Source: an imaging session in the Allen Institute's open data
# A resting visual cortex that prefers grey pauses to gratings

A screen full of moving, high-contrast stripes ought to excite the visual cortex. In this mouse, as long as it sat still, mean activity was higher once the screen had been plain grey for more than about half a second. Each grating drove a tuned minority and held a larger group down. When a grating ended, most cells dipped together and then rebounded, just as the next grating was due. Once the mouse ran, gratings beat grey and the rebound in the upper layers disappeared.

These habits matter because the experiment was designed to find signals of prediction. Activity that rises when a stimulus is missing, or arrives when one is expected, looks like such a signal. Here the circuit produced much of that activity even when the next stimulus could not be timed.

## The circuit and the experiment

The primary visual cortex (V1) receives the eye's signals through the thalamus. The neighbouring lateromedial area (LM) is one of its main targets and sends feedback to it. Predictive theories hold that such loops learn what comes next and respond most to what they failed to foresee.

Two-photon imaging followed 1,922 cell bodies for 74 minutes in one 110-day-old male mouse: 911 in V1 and 1,011 in LM. Each area was sampled at four depths between 60 and 394 µm, roughly from the top of layer 2 to layer 4 or upper layer 5. The calcium indicator, jGCaMP8s, was concentrated in cell bodies and expressed without regard to neuron type, so excitatory and inhibitory cells are mixed. Activity is given as the percentage rise of fluorescence above baseline, sampled about every 0.1 s.

The mouse had no task. It was still for 85% of the session and ran for 11%. For 28 minutes it watched a repeating sequence of drifting gratings at 90°, 45°, 0° and 45°, followed by grey, each item lasting 0.27 s. In 140 of 1,248 sequences the third item was replaced, 35 times each by a blank, a second 45°, a 90° or a field listed as having no stripes.

Before and after the sequence came single gratings in a regular rhythm, 0.37 s on and 0.33 s off, with occasional omissions. Later came gratings back to back in random order, the 0° grating repeated at irregular gaps, a continuous grating, a noise film shown twice and small patches that mapped where cells look. The records do not say what the mouse had seen on earlier days.

The cells had ordinary visual properties. In both areas 70% distinguished among grating directions, and 31% of all cells were both tuned and driven above their grey-screen level. Responses to the film were repeatable in 78%.

## 1. Gratings suppress the resting circuit, and running reverses this

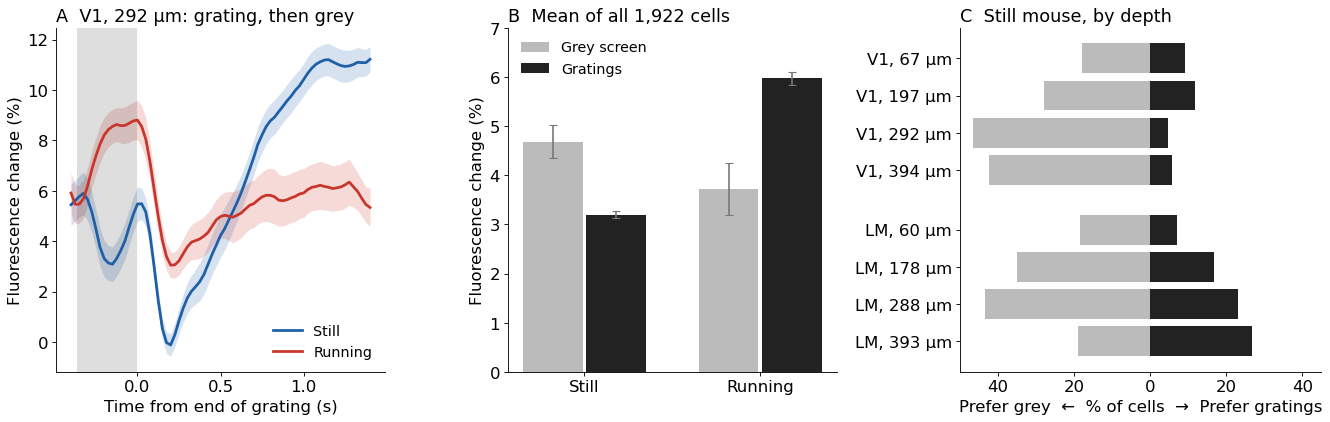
In the still mouse, mean activity was 4.7% when a grating was omitted and 3.2% when one was shown. Grey won in seven of the eight planes, the exception being the deepest in LM. In all, 608 cells (32%) were significantly more active on grey than on the average grating, and 264 (14%) showed the opposite preference. The imbalance was greatest in V1 at 292 µm, where 46% preferred grey and 5% preferred gratings.

The preference was a stable property. Of the cells that showed it before the sequence, 96% leaned the same way half an hour later. Part of the signal is shared with the neuropil, the surrounding mesh of fibres. Removing that glow entirely, which probably overcorrects, left 19% preferring grey and 12% preferring gratings.

These cells did not need an omission. When the gaps varied at random, 85% of them also rose during the ordinary long gaps. In V1 they recovered half of their activity 0.6 s after a grating ended and nearly all of it by 1 s. In LM they reached halfway sooner, at 0.4 to 0.5 s. Short gaps left the population quieter than gratings did, and plain grey never lasted beyond a few seconds. The grey-preferring cells could also be driven by vision, since 85% followed the noise film reliably.

During running, gratings won in all eight planes, giving 6.0% against 3.7% for grey. Only seven omissions fell during running, but 41 long gaps in the irregular block showed the same reversal, with 5.1% for the grating and 2.8% for grey.

Other work has shown that large stimuli drive most V1 neurons less than smaller ones do, and that locomotion weakens this surround suppression (Ayaz et al., 2013). The likely explanation here is that a full-screen grating recruits more inhibition than excitation in a resting animal. The slow climb on grey would then be release from that inhibition. Inhibition itself was not measured.

## 2. A rebound arrives just when the next grating is due

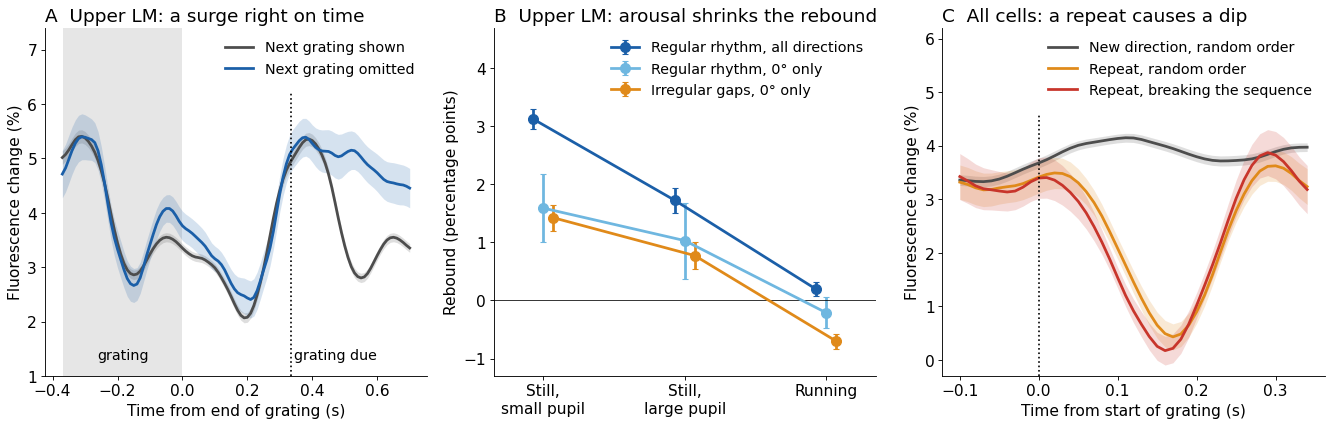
In the quiet mouse, the end of a grating set off a fast, shared event. Activity reached a trough 0.19 to 0.22 s later in all eight planes and then sprang back. The dip was significant in 67% of cells and the rebound in 72%, or in 33% and 39% with the neuropil entirely removed. The start of a grating was followed by a similar dip, at the same delay, in 66% of cells.

In the upper two planes of LM, the rebound peaked 0.35 to 0.4 s after the grating ended. Since the next grating began at 0.33 s, this peak looks like a response to it. Yet it was just as large when that grating never came: a rise of 2.8 percentage points on omissions and 2.9 on other trials. Most of the apparent onset response of these layers was already under way before the stimulus appeared.

This rebound depended on the animal's state. It measured 3.0 points when the mouse was still with a small pupil, 1.7 when it was still with a large pupil, and about 0.2 when it ran. Near 290 µm, in both areas, some rebound survived running. At similar pupil sizes the upper LM rebound was the same before and after the sequence, at 3.0 and 2.9 points.

It also depended on the grating that had just ended, measuring 4.6 points after 90° or 270° but only 1.6 after 0°. With irregular gaps, when the next onset could not be timed, 0° gave almost the same rebound, 1.4 points. Upper LM thus showed no clear gain from a predictable rhythm. In V1 the same comparison gave about 2 points against 0.9, a difference too uncertain to credit to expectation.

Visual stimuli are known to evoke 3 to 5 Hz oscillations in mouse V1 (Einstein et al., 2017). Such rhythms have been tied to the loop between thalamus and cortex (Nestvogel and McCormick, 2022), and similar ones emerge with familiarity (Gao et al., 2021). My guess is that the dip and rebound are one cycle of this kind, whose duration happens to match the gap between gratings. The fit is imperfect, because Einstein and colleagues found their oscillation about equally often at high and low arousal.

## 3. A repeated grating briefly quiets the population

When the sequence broke by repeating the 45° grating, activity dropped sharply. The mean of all cells fell by 3.3 points (1.8 with the neuropil removed), reached its lowest value after about 0.16 s and had recovered by 0.3 s. The fall was as deep as that caused by replacing the grating with a blank (3.1 points). In LM at 288 µm it reached 7.2 points.

The broken rule was not the cause. Chance repeats in the random stream produced almost the same time course and a fall of 3.1 points. Among changes from one grating to another, the effect was specific to repetition. A turn of 22.5° gave a fall of about 1 point, a reversal of direction gave almost none, and other turns gave a slight rise.

The probable trigger lies in the stimulus. Each grating is listed as starting from the same stripe position and drifts about half a cycle while it is shown. A repeat should therefore swap light and dark stripes abruptly across the whole screen. That jolt could evoke widespread inhibition without recruiting a fresh set of direction-tuned cells to offset it. This is an inference, as the displayed frames were not available.

## 4. The missing item leaves almost no trace

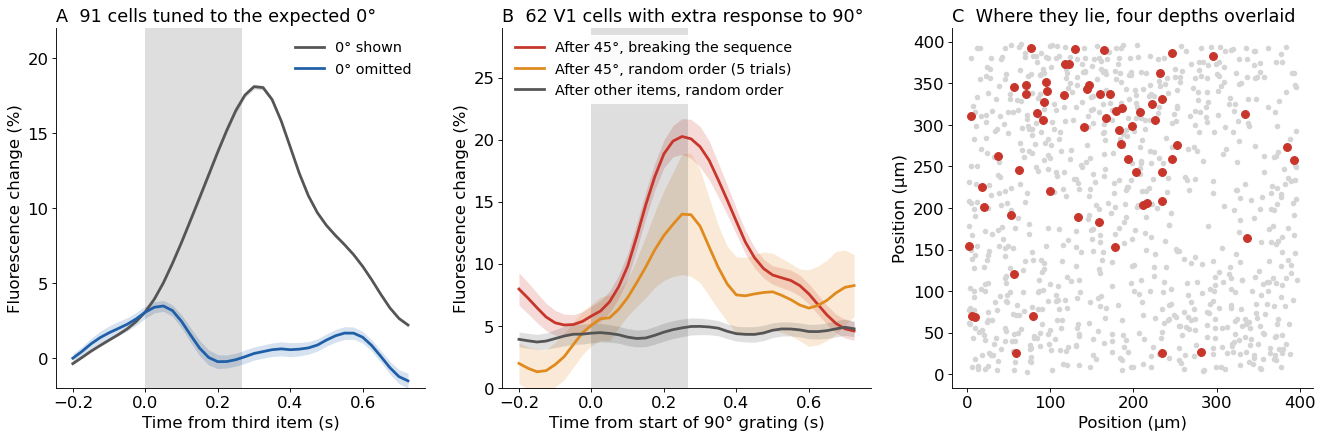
The 91 cells tuned to 0°, the expected third item, averaged 15% when it was shown and 0.3% when a blank took its place. They did not fill it in, even late in a run of more than a thousand presentations.

Other cells hardly marked its absence either. The sequence contains a useful comparison, because its scheduled grey pause also follows a 45° grating, so a cell that tracked its place in the sequence should tell the two apart. Only 17 of 1,922 cells distinguished the unexpected blank from the scheduled one while it lasted. The eight that were more active were all tuned to 90°, and were probably still fading from the first item.

The 83 cells tuned to 90° also paid little regard to surprise. They gave 17% when their grating intruded in third place, 15% in its proper first place and 20% in the random stream. These cells mostly reported what was on the screen.

The stripeless field did recruit cells of its own. Twenty-eight, 17 of them in deepest LM, averaged 29% for it against 6% for the blank. It was also the only violation to change the pupil, which narrowed by about 4%; none altered running. A change in screen brightness is the likely cause, but this stimulus appeared nowhere else, so surprise cannot be excluded.

After four days of training, V1 cells have been found to signal an omitted sequence element, though not a substituted one (Knudstrup et al., 2024, preprint). In that study the preceding grating stayed on during the omission. Half an hour of exposure may simply be too short to build such a signal.

## 5. A patch of V1 favours the intruding grating

The best candidate for an error signal came from a different set of cells. Sixty-two V1 neurons (6.8%) responded more to the intruding 90° than to either the standard item or a 90° in random order. LM had only 23 such cells (2.3%), although the two imaged regions viewed somewhat different parts of the screen.

The V1 cells averaged 17% for the intruder, against 4.6% for the same grating in random order and 5.4% at the start of the sequence. A similar gap held on trials not used to choose the cells. Only four of the 62 belonged to the 90°-tuned group, and 52 lay at the two middle depths. Their response did not grow or fade reliably over its 35 occurrences.

They also clustered. Among pairs from different depths, 17% lay within 75 µm of each other along the cortical surface, against 10% expected for cells of similar signal quality.

The intruding 90° always followed a 45°, and that pair arose five times by chance in the random stream. On three of those occasions the cells responded about as strongly as they did to the violation, and on two they did not. Their mean of 11% ranked this pair third among all 196 grating pairs, with the step from 22.5° to 90° close behind. So few trials cannot settle the matter, but they suggest that about half of the extra response belongs to the step between gratings, whatever the context.

Neighbouring V1 cells look at neighbouring parts of the screen. My guess is that such steps produce an especially effective local change of light and dark in the region the patch views. An added contribution from surprise remains possible.

## 6. Tuned cells barely tire over half an hour

The 263 cells tuned to the three sequence gratings responded with 12.9% in the first five minutes and 14.0% in the last five, with the mouse still. The very first minute was slightly higher, at about 14.5%. Single-grating responses were 1.21 times as large after the sequence as before it, and that factor was the same for the three rehearsed directions and the eleven others. The general rise may reflect the wider pupil later in the session.

LM did adapt briefly. Its cells tuned to 0° reached 25% after a gap of 0.15 s and 27% after a gap of 1.5 s, but the first figure includes calcium left from the previous grating. Allowing for that, they lost about a fifth of their response, and had largely recovered after 0.5 s. V1 cells reached 7.5% and 7.7% and lost little.

Large declines came when something new began. Mean activity in LM at 178 µm fell from 10.8% to 4.1% within the first minute of the session. It fell about as far in the first minute of the film, so the cause need not be optical. Brief, drifting gratings may give each cell enough rest to avoid lasting fatigue, or adaptation may have largely run its course before the sequence began.

## 7. Arousal favours the deep cells

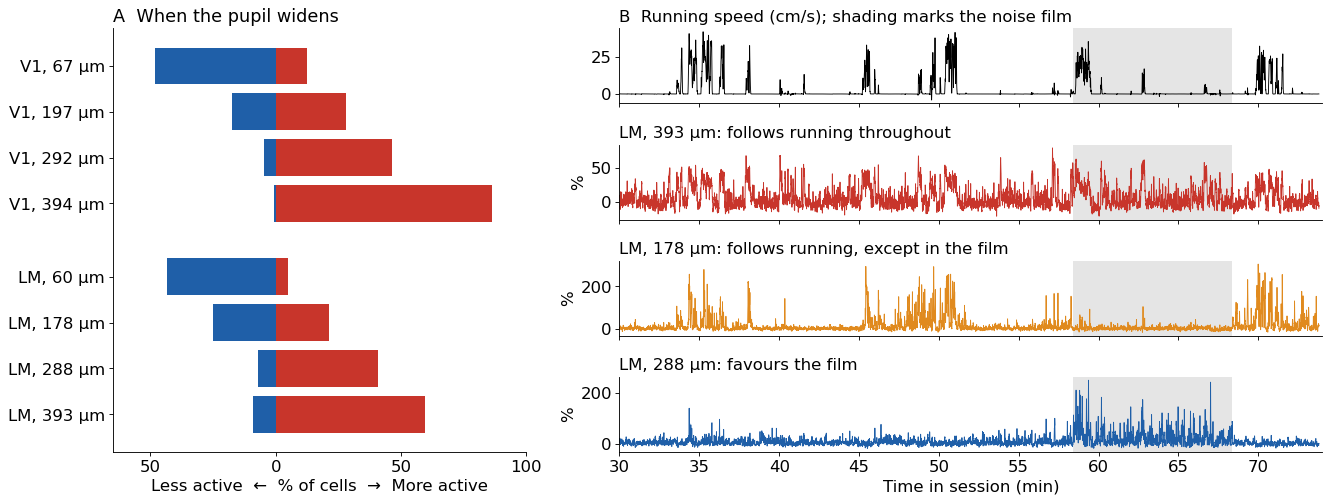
The effect of arousal changed steadily with depth. From the shallowest to the deepest V1 plane, the share of cells whose activity rose with pupil size was 12%, 28%, 46% and 86%. In LM it was 5%, 21%, 41% and 60%. Near the surface the usual relation was the opposite: 48% of V1 cells and 43% of LM cells dimmed as the pupil widened. Most individual correlations were weak, with medians running from −0.06 at the top to 0.16 at the bottom of V1.

The gradient appeared in both halves of the session. Removing the neuropil signal flattened its deep end, to 53% in V1 and 32% in LM. It was also weaker when the mouse was still, so running supplies much of it. Large calcium transients, which slow changes in blood flow are unlikely to mimic, also favoured depth. Running multiplied their rate by 3.6 in deepest V1 and 2.0 in deepest LM, but by 1.1 and 0.6 at the surface. Superficial suppression is thus better supported in LM than in V1, where the dimming may be partly an imaging artefact.

Horizontal distance mattered less. Correlations between V1 cells fell only from 0.08 at 15–30 µm to 0.06 at 200–400 µm, and in LM from 0.05 to 0.03. Neighbours were scarcely more alike in direction tuning than distant cells.

A plausible mechanism is that arousal increases thalamic drive to the deeper cells, while extra inhibition cancels it near the surface. The superficial cells would also lose the rebounds that activate them at rest.

## 8. A few LM cells go to extremes

One cell at 178 µm combined a preference for running with a preference for grey. During running it reached 153% in the grey gaps and 65% during gratings. The noise film nearly silenced it: running then gave 8%, compared with 71% during running elsewhere. Inhibitory neurons that express the peptide VIP are known to be activated by locomotion and suppressed by high contrast (Millman et al., 2020). This cell could be one of them, though its type is unknown.

A cell at 393 µm followed running whatever was on the screen, rising from 2% at rest to 32%. It had no clear direction tuning and no repeatable response to the film. Seven of the twelve cells most closely tied to running shared its plane, which suggests that input about movement or arousal is especially strong there.

A third cell, at 288 µm, saved its largest responses for the film. Its peaks there were about four times those during the sequence, and they recurred at the same moments in both showings (correlation 0.61). It probably needs a local pattern that uniform stripes do not contain.

## What this session shows

In this one mouse, tuned cells in V1 and LM reported each grating steadily for half an hour. Around them, a larger population was suppressed by gratings, dipped when one started, stopped or repeated, and rebounded on a timescale of its own. Behavioural state changed the sign of the average visual response, whereas breaking the sequence had few effects that the stimuli themselves could not plausibly explain. The V1 patch is the clearest place where expectation may still play a part.

